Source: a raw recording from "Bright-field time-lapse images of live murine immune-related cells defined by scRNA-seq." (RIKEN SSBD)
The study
The depositors filmed single live mouse cells without labels, then isolated each with an automated cell picker and profiled it by single-cell RNA sequencing, which gave its type. One set covers three cell lines (T cell, leukemia, hematopoietic progenitor); the other covers primary blood CD4+ T, CD8+ T and B cells.

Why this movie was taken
It is one of many single-cell recordings pairing label-free appearance over time with a sequencing-defined type. This cell was assigned to the hematopoietic progenitor line; the lines were apparently imaged as a mixture (inferred from the file name). No treatment, stimulus or control is recorded; medium, temperature and substrate are unknown. Greyscale bright field, one focal plane, Nikon Ti2-E inverted microscope, 20x objective. Brightness is optical contrast and depends on focus; there is no reporter. Single panel, 30 frames, 1 min apart, 0 to 29 min. The field is 32 x 32 µm, enlarged 4x to 0.08 µm per pixel, with fixed contrast and no frames dropped or averaged. The crop appears re-centred on the cell in each frame (inferred), so travel across the dish cannot be judged.

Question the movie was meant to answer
What do the outline, surface and internal texture of a cell of this type look like in bright field, and do they change over 29 minutes?

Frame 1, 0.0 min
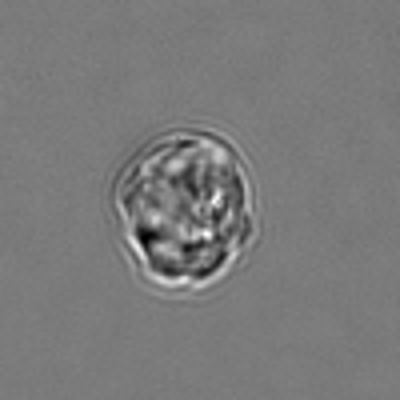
This is a single living mouse hematopoietic progenitor, of a line that sequencing identified after filming. Such progenitor lines mostly grow in suspension as proliferating cells, with a large nucleus in a thin rim of cytoplasm holding mitochondria, vesicles and ribosomes. They need not stay round: human CD34+ progenitors in culture can polarise, with an actin-rich leading edge and a rear uropod (PMC2794375). Beneath the membrane, an actin-myosin cortex holds the cell under tension. Where that cortex weakens or detaches, pressure pushes out a bleb; where actin polymerises against the membrane, a ruffle or lobe forms. With no stimulus recorded, the movie asks how much the cell remodels its surface and contents on its own.

At the start the cell is roughly 11 by 12.5 µm, compact, and has an unbroken boundary, which fits an intact cell. Its cortex is not evenly rounded: the outline has shallow lobes, a small notch at one end, and a low bulge on one flank that could be a bleb or a ruffle seen edge-on. The interior is coarsely textured, with small, strongly refracting bodies clustered in one half, probably vesicles, granules or lipid droplets. No nuclear border can be drawn with confidence, because surface folds and organelles overlap in this single focal plane. One frame cannot show whether the lobes are active protrusions or fixed folds, nor prove viability.

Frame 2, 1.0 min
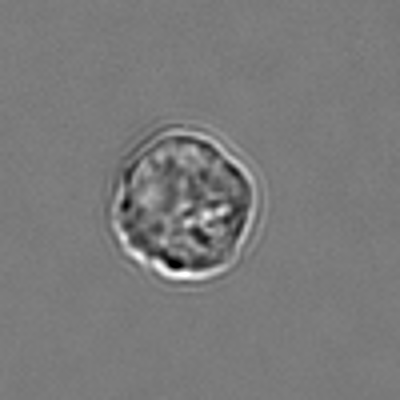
The progenitor is reshaping its surface within a minute, so at least some of the lobes in the first frame were not fixed folds. The flank bulge is gone, the notched end has smoothed into a broad curve, and the shoulder higher on the same flank now pushes out as a blunt corner. The cell has shortened from about 12.5 to just under 12 µm with little change in width, and its boundary is still continuous. Probably cortical actomyosin is pulling in one region while another yields or is pushed out by actin. Loss of the bulge in one minute suits either a retracting bleb or a folding ruffle.

The refractile bodies stay in the same half but now form a short oblique row, so organelles have shifted or the cell has turned. A small indentation now sits round the edge from the old notch, which could mean that a floating or loosely attached cell rolled. Rolling or a slight focus change could explain part of the new outline and texture.

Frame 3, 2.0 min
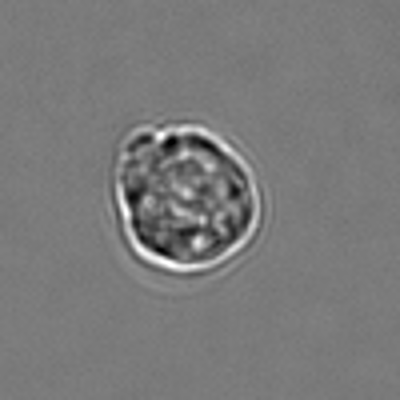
The progenitor has put out a new lobe, about 3 µm wide, where its edge was nearly straight a minute ago, and a sharp cleft now separates it from the main body. Elsewhere the sharp edge has smoothed: the earlier indentation is gone and the blunt shoulder has rounded off. Roughly opposite the lobe, a very faint, broad crescent, about 1.5 µm deep, has also appeared outside the sharp edge, where there was none a minute ago. The cortex is probably yielding there too, at a height out of focus. Protrusion and smoothing thus continue in different places, with little change in the size of the main body. The lobe could be a bleb, pushed out by pressure where the cortex is weak, or an actin-driven ruffle. Dark texture inside it argues weakly against a fresh bleb, which is usually clear at first.

The oblique row of refractile bodies has given way to scattered spots, including one near the edge opposite the lobe. The old indentation did not simply turn in plane to become this cleft, because the refractile bodies did not turn with it. Tumbling out of the plane, probably combined with organelle movement or a focus shift, remains possible.

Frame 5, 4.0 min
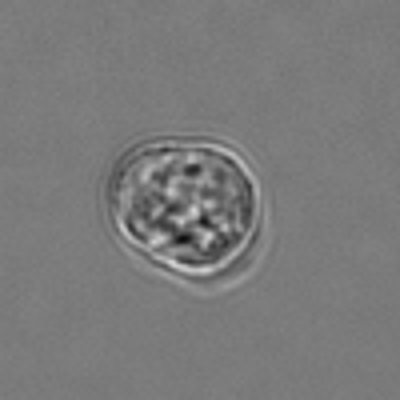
The progenitor takes back its lobe, rounds up, then loses that roundness again. By 3 min the lobe and cleft are gone and the sharply outlined body is nearly circular, about 11 µm across. By 4 min it is roughly 12 by 10.5 µm, with a flattened flank leading to a blunt corner and a broad shoulder near the former lobe. Cortical tension probably drew the lobe in and briefly evened out the surface before contraction or yielding became uneven again. The lobe was visible in only one frame, so it lasted under two minutes. Blebs in other cells grow for about 10 to 30 s and retract over 1 to 2 min (PMC4632591), but ruffles can be as brief, so its origin stays open.

Even the round stage is not free of protrusion. The faint crescent seen at 2 min is still there at 3 min, and by 4 min it is a clear rim 1.5 to 2 µm deep beyond the flattened flank and blunt corner, so the cortex is probably still yielding on that side.

The strongly refracting bodies gather near the middle at 3 min, then appear more dispersed, still mostly in the half toward the blunt corner. Organelle movement or tumbling could explain this, but edge contrast drops sharply at 3 min, which suggests a focus or height change that could also hide part of the lobe.

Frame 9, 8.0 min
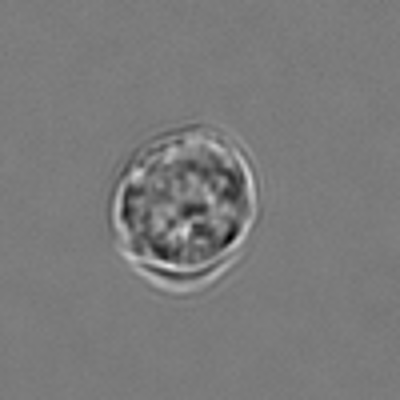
The progenitor now carries a broad, clear cap of cytoplasm along one side, outside the compact body that holds its organelles. The faint rim of the previous minutes has become, by 5 min, a smooth crescent about 2 µm deep. It then shifts round the edge and thins by 7 min, before standing out sharply again on nearly the original side at 8 min. The lack of coarse texture suits a wide bleb that excludes organelles, or a thin actin-rich lamella. Its persistence on roughly this side since 2 min, about six minutes, fits one shifting or repeatedly renewed protrusion better than a single short-lived bleb. Part of the cell edge lying at another height could look similar, since it is often faint.

The opposite cortex also stays unsettled: it lifts clear of the granular body at 6 min, is notched at 7 min, and bulges bluntly at 8 min. Organelle texture changes each minute, so tumbling remains possible.

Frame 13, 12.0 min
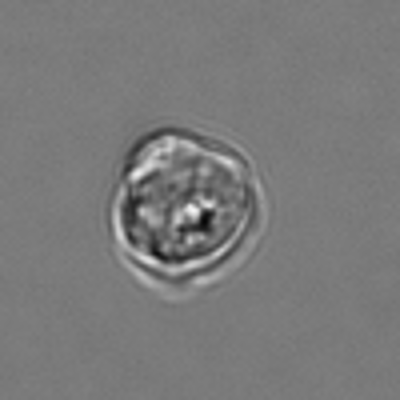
The progenitor keeps rebuilding its clear cap on the same side while the opposite cortex buckles and bulges. The cap thins by 9 min, spreads along the neighbouring flank by 10 min, is almost gone at 11 min, and by 12 min is again about 2 µm deep, its two sides now meeting in a blurred outward point. This favours repeated renewal over one lasting protrusion. The point suggests two lobes meeting at different heights, since a single pressure-driven bleb would be expected to round off. Cycles of cortical weakening and repair, or bursts of actin assembly, could produce this; tumbling or a height change could also hide the cap at 11 min.

Opposite the cap, the edge roughens at 9 to 10 min, is notched at 11 min, and by 12 min carries a smooth lobe about 5 to 6 µm wide, with bright texture at its base. Protrusion at both ends suggests the cell has no single stable front.

The refractile bodies gather into a compact off-centre cluster at 10 min, loosen at 11 min and tighten again at 12 min. Vesicles or granules may be grouping, perhaps near the centrosome, but rotation or focus could also make them look clustered.

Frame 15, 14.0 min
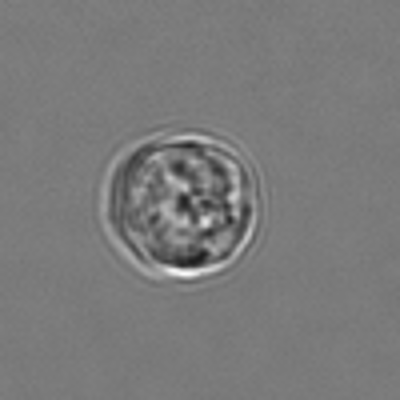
The progenitor draws in both of its opposed protrusions and rounds up, as it did at 3 min. By 13 min the cap has shrunk to a thin crescent and the opposite lobe has flattened into a shallow rim. By 14 min the main body is nearly circular, about 11 µm across. Near-simultaneous loss at both ends suggests that cortical tension recovered across the whole cell, although tumbling could also swing both protrusions out of view.

The rounding is incomplete: a clear rim about 1 to 1.5 µm deep now lies along the flank between the two former protrusions. This weakens the idea that the cap is always rebuilt on one side. The weak site has probably moved round the cortex, or the cell has turned.

The refractile cluster breaks up into scattered spots by 13 min, then into more evenly spread texture, so it was not a lasting organelle grouping. Mixing during contraction could do this, but so could rotation or a focus change.

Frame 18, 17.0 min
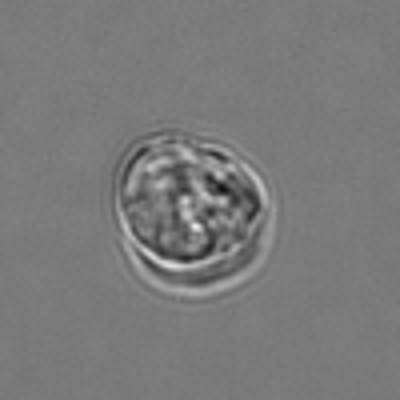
The progenitor's rounding does not last: its clear protrusion grows again and changes sides from minute to minute. By 15 min the flank rim has become a crescent nearly 2 µm deep, spreading from that flank round to the neighbouring side. By 16 min that crescent has gone, the body is angular, and a clear lobe stands out on the roughly opposite shoulder. By 17 min this lobe has disappeared and a cap about 2 µm deep again covers much of the former side, while the body narrows to a blunt corner beside it.

The refractile bodies stay central or in the same half throughout, so simple in-plane turning is unlikely, though tumbling or a height change is not excluded. Probably the cortex weakens and recovers in different places. In other rounded cells, blebs can travel round the edge as "circus movements"; one-minute sampling cannot distinguish that from separate blebs or lamellae. The sharp inner arc could be cortex left at a bleb's base, or just the body's edge at another height.

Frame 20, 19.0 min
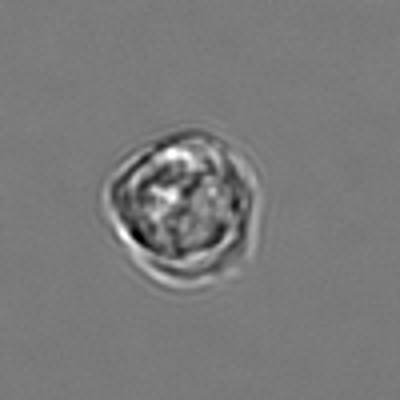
The progenitor shifts its clear cap round the cortex, then seems to split it. By 18 min the cap has spread from its former side to the neighbouring flank, ending at a notch, while the opposite surface crumples and the whole cell lengthens to about 14 µm. By 19 min it is back to about 12.5 µm across, with a crescent on the original side, a straight-edged rim along the flank, and a blunt corner on the far side of the body. The nested arcs at 18 min could be old cortex left as membrane advanced in steps, as in some blebbing cells, but overlapping folds would look similar.

Between the two parts of the cap the outline fades at 19 min. Two lobes meeting at different heights, or membrane out of focus, probably explain this; the intact-looking body gives no clear sign of rupture.

The brightest refractile bodies now lie in the half away from the flank rim, so organelles have moved or the cell has tumbled.

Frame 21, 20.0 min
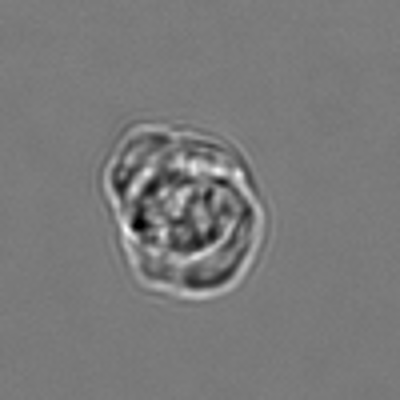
The progenitor now protrudes at both ends at once, lengthening from about 12.5 to 14 µm. The split cap has become one clear region up to 3 µm deep under a continuous edge, so the faded outline at 19 min was probably membrane out of focus, not rupture. A shallow dip and faint internal seam still suggest two adjoining lobes. Near the opposite end, beside the body's former blunt corner, a new lobe about 7 µm across its base stands out between two notches. It holds some texture, so it is less like a fresh, empty bleb than the cap is.

The granular region between them, about 9 by 7 µm, is bounded by the inner arcs of the two protrusions. Cortical contraction may be squeezing cytoplasm into both lobes and shrinking a separate central body. Equally, two broad lobes may lie at different heights, so that this region is only where they overlap. Its brightest refractile material now lines the side facing the new lobe, but a dark spot near one edge has barely moved, which argues weakly against a large tumble.

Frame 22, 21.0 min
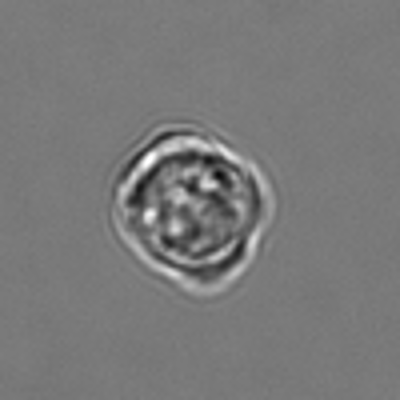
The progenitor pulls back from its two-ended shape and partly rounds up, as it did at 3 and 14 min. The textured lobe has merged into the body's outline, leaving only a bright, smooth band, and the opposite cap has shrunk to a peaked remnant about 2 µm deep that tapers along one flank. The cell shortens from about 14 to 13 µm, while its granular body looks rounder and larger, about 10 by 9 µm. Cortical tension probably drew both lobes in and returned cytoplasm to the body, although less overlap from folds could make it look larger too. Rounding is again incomplete: a shallow bulge about 5 µm wide now lies between two notches on the other flank, so the cortex is already yielding at a new site.

The dark spot near the edge has gone, and a bright one lies close to its place. One body changing height could reverse contrast this way, so the spot no longer argues against tumbling.

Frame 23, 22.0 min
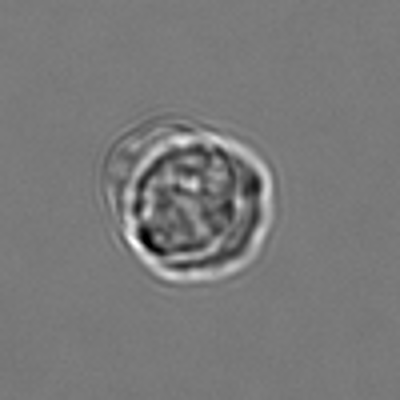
The progenitor again protrudes on opposite sides, so the partial rounding at 21 min lasted no more than about a minute. The peaked cap remnant has smoothed and now joins the flank where the shallow bulge lay, forming one crescent about 2 µm deep under a mostly even edge. Cytoplasm has probably spread sideways as cortex next to the old cap yielded, which fits a protrusion travelling round the edge. A separate bleb merging with the cap would look similar.

On the other side, where the textured lobe was drawn in, a broad, faint lobe extends about 2 µm beyond the body, bringing the whole cell to about 14 µm long. Its weak outline and faint texture suggest a thin lamella or a bleb lying out of focus. The body's edge stays sharp and continuous beneath it, with no clear sign of rupture.

A dark body now lies inside the crescent, so the cap is not completely free of organelles, unless a surface fold makes this contrast.

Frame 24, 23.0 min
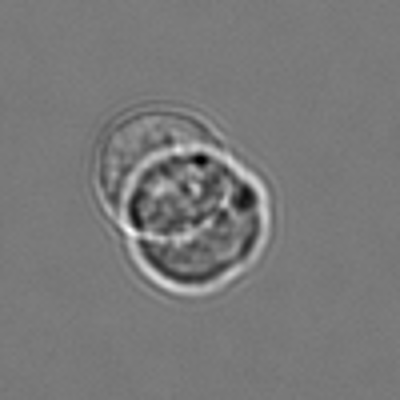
The progenitor enlarges both opposed protrusions together, lengthening from about 14 to 15.5 µm. The faint lobe is now a smooth, well-outlined dome about 3.5 µm deep, and the opposite crescent has doubled to about 4 µm. Their rounded edges favour pressure-driven lobes over thin lamellae, and fine texture inside both suggests cytoplasm has flowed in.

The outline now reads as two overlapping discs, each about 11 µm across, with centres about 4 µm apart, and the coarse-textured region between, about 8.5 by 7 µm, is where they cross at the notches. The cell is therefore probably two-lobed, with a shallow neck, and tilted so that its lobes lie at different heights. The apparent shrinking of the granular region is then not good evidence of squeezing. If the lobes were nearly spherical, together they would hold only about a sixth more than a 12 µm sphere, so one cell of constant volume could make this shape by flattening slightly. Two stacked cells would look similar and cannot be excluded here, though no division has been seen.

The dark body at the base of the crescent persists and is about 1.7 µm wide. It may be a vesicle or vacuole, but it lies close to where the two outlines meet, so a steep fold remains possible.

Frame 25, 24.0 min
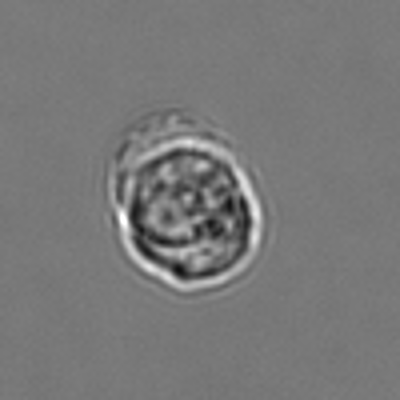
The progenitor takes its faint dome partly back, while the sharply outlined rest of the cell stays about 11 to 12 µm across. The dome drops from about 3.5 to 2.3 µm deep, and its smooth edge becomes faint and irregular over wrinkled texture. In other blebbing cells, a cortex reforms under the bleb's membrane and its contraction pulls the bleb in and wrinkles it (PMC4632591), which would fit here. A dome moving out of focus could look similar. Its shrinkage weakens the two-stacked-cells idea without excluding it, because a second cell could slide underneath.

The opposite protrusion lasts but becomes uneven: one side has flattened and thinned, leaving a blunt corner where the cortex is probably pulling harder. The inner arc persists but is now mainly dark, so its height or focus has probably changed.

The large dark body has left the edge, and smaller dark spots lie about 3 µm inward. It may have moved, broken up or changed height, or been a fold that has since opened.

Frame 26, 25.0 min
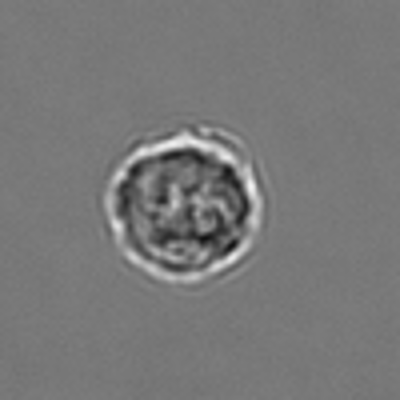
The progenitor finishes drawing in its faint dome and rounds up, as it did at 3, 14 and, partly, 21 min. Over two minutes the dome has gone from about 3.5 µm deep to nothing clear, and the whole cell has shortened from about 15.5 to 12 µm; in the last of them it also became slightly wider. Recovered cortical tension probably pulled the crumpled membrane in and returned its cytoplasm to the body, consistent with bleb retraction. The opposite blunt corner has also smoothed, so the tension seems to act on both sides. With one nearly circular outline left, two stacked cells are now unlikely, since a second would have to lie almost exactly underneath.

Rounding is again incomplete: a small peak and a faint rim about 1 µm deep remain beside the dome's former site, either its remnant or a new protrusion. The inner arc has broken into patches among mixed texture, which fits fading overlap between lobes, although tumbling or focus could also contribute.

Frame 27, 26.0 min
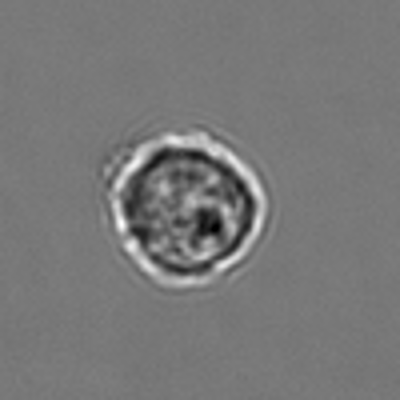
The progenitor stays nearly round for a second minute, still about 12 µm across, where earlier rounding was lost or already giving way by the next frame. Cortical tension is probably fairly even all round, leaving no weak site where a large lobe could push out. The small peak has flattened into a low, rough stretch, and the faint rim beside it is gone, so that rim was more likely a remnant, or a very brief protrusion, than the start of a new cap. The surface is not quiet, though: a beaded fringe about 1 µm deep now edges the shoulder where the dome stood two to three minutes ago. The same stretch of cortex has probably put out a small ruffle or bleb again, or crumpled membrane left from the dome has come back into view. A blunt corner has formed on another flank.

Inside, the last patches of the arc have given way to mixed texture, and a very dark body about 2 µm wide now stands off-centre. Scattered dark material lay near there a minute ago, so organelles may have clustered, or a vacuole may have come into focus; tumbling could do either.

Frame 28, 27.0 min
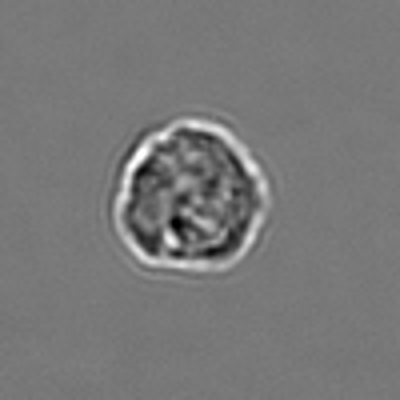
The progenitor loses its roundness after about two minutes, so its cortical tension has probably become uneven again. The rough stretch left by the old peak has filled out into a smooth, low lobe, with a notch separating it from the neighbouring shoulder. The opposite flank has flattened over about 6 µm between two blunt corners. The cell still measures about 12 µm each way, so it has probably shifted cytoplasm from tightening cortex toward yielding cortex rather than swelled. The lobe holds texture right up to its edge, unlike the earlier clear caps, so it could be a broad yielding of the cortex as well as a bleb or an actin-driven lobe. The beaded fringe is gone, which fits a brief ruffle or crumpled bleb drawn in, or one that left focus.

The large dark body no longer stands out; a smaller dark spot, paired with a very bright one, now lies nearly 3 µm away, close to the flattened flank. This could be a moved or newly focused granule or vesicle, and tumbling could contribute to both the inner and outer changes.

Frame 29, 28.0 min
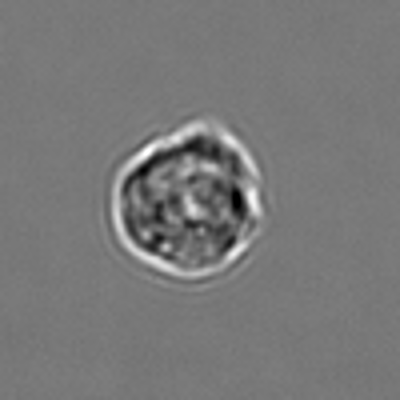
The progenitor moves its uneven cortex to new places again without growing much, measuring about 12.5 µm across. The low lobe has narrowed into a blunt peak between straighter flanks, and its notch has become shallow, so the cortex is probably tightening on either side of it. The opposite flank, flat a minute ago, has rounded outward, probably as its cortex relaxed and cytoplasm returned.

One side that was a gentle corner now looks buckled: its outline breaks into short, offset segments with a small faint pocket, which suggests folded membrane, perhaps a small bleb or ruffle being drawn in. The edge also fades at the peak, but with the body intact, membrane out of focus is likelier than rupture.

A very dark patch about 2 µm long lies against the buckled edge. Its bright neighbour suggests a steep fold as much as an organelle. The earlier dark-bright pair has gone, leaving small bright spots near that side, so granules have moved, or tumbling has changed which ones are in focus.

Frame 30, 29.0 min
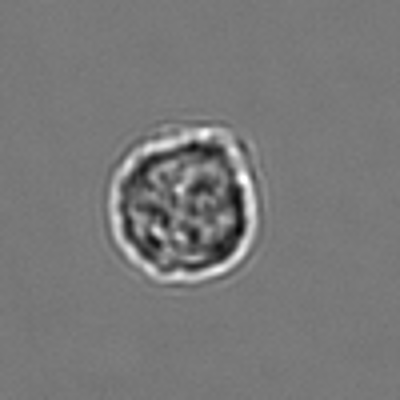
The progenitor smooths its buckled side and ends the movie compact, about 12 by 12.5 µm, close to its starting size. The broken, offset segments have become one continuous curve and the pocket is gone, which fits folded membrane or a small bleb drawn in as cortical tension recovered there. The edge that faded at the peak is also unbroken now, further evidence against rupture. The cortex is still uneven: the peak has become a blunt corner beside a straight flank, with faint fringes just outside it, possibly thin membrane out of focus.

The very dark patch has given way to a long, narrow band beneath the smoothed edge, so it was more likely contrast from a fold or steep edge than an organelle. Small bright and dark bodies remain in the half away from the corner, rearranged by movement, tumbling or focus.

Over 29 minutes, this cell repeatedly protruded and partly rounded up, without dividing or settling on a lasting front. The movie cannot show whether this is typical of the line or what drives it.

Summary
A hematopoietic progenitor's shape depends on its actin-myosin cortex, which resists internal pressure. Where the cortex weakens, pressure can push out a bleb; where actin polymerises, a ruffle or lamella forms. Recovered tension draws either back. In this movie, the cell's surface changed within the first minute, and a lobe with a cleft came and went by 3 min. A faint crescent appeared at 2 min, and from 4 to 22 min clear caps about 1 to 3 µm deep repeatedly appeared, thinned and shifted round the edge, often with lobes opposite. The body partly rounded up at 3, 14 and 21 min. The cell then extended to about 15.5 µm at 23 min, when it looked like two overlapping discs about 11 µm wide, probably one tilted, two-lobed cell. It drew in the dome-shaped lobe by 25 min and stayed nearly round through 26 min. Smaller lobes, corners and folds followed until 29 min, when it was again about 12 µm across. Cycles of cortical weakening and recovery probably explain this, but the movie shows neither actin nor myosin.

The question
The movie answers this clearly for outline and surface, and partly for internal texture. This cell is rounded but uneven, about 11 to 12.5 µm across when compact, with lobes, notches and transient clear caps. Its outline changes repeatedly: compare the opposed protrusions at 12 and 20 min with the near-round cell at 25 min and the blunt corner at 29 min. The interior stays coarse, with small refractile bodies that seem to cluster and disperse. No granule can be followed with confidence for long, whereas dark bodies stay recognisable through one T-cell and one leukemia recording of the same set, so tumbling or focus could produce much of the change here. No nucleus can be drawn with confidence. This behaviour is not shared by every cell of the line: of three other recordings, one cell stayed nearly round for all 29 minutes, while two kept forming lobes or ruffles. So few cells cannot show what is typical or what distinguishes the line from the other types.

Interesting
1. The cell protrudes on opposite sides (12, 20, 22 to 23 min). It may lack a stable front, have cortex that yields at several sites, or form a neck between two lobes. Another cell of the line, seen side-on, carried a lobe set off by a neck. I am fairly sure of the opposed shapes, less of their cause. Imaging labelled actin, myosin and membrane every few seconds, in three dimensions, would separate blebs from lamellae; myosin inhibition would test the role of contraction.

2. Both protrusions sometimes shrink together as the cell rounds up (12 to 14, 20 to 21, 23 to 25 min). This could reflect whole-cell pulses of contraction, but there are too few events to establish a rhythm, and tumbling could contribute. Longer movies with volume measurements and a RhoA activity or myosin reporter would test it.

3. Large clear caps are absent after 25 min, although small-scale remodelling continues. The cell may have become more evenly tense. However, its edge contrast from 22 min is nearly three times its average from 3 to 21 min, so it has probably changed height relative to the focal plane, which could hide faint caps. My confidence in a real change of state is low. Longer focal-stack recordings of many cells, with viability and cell-cycle markers, would show whether such a shift recurs.

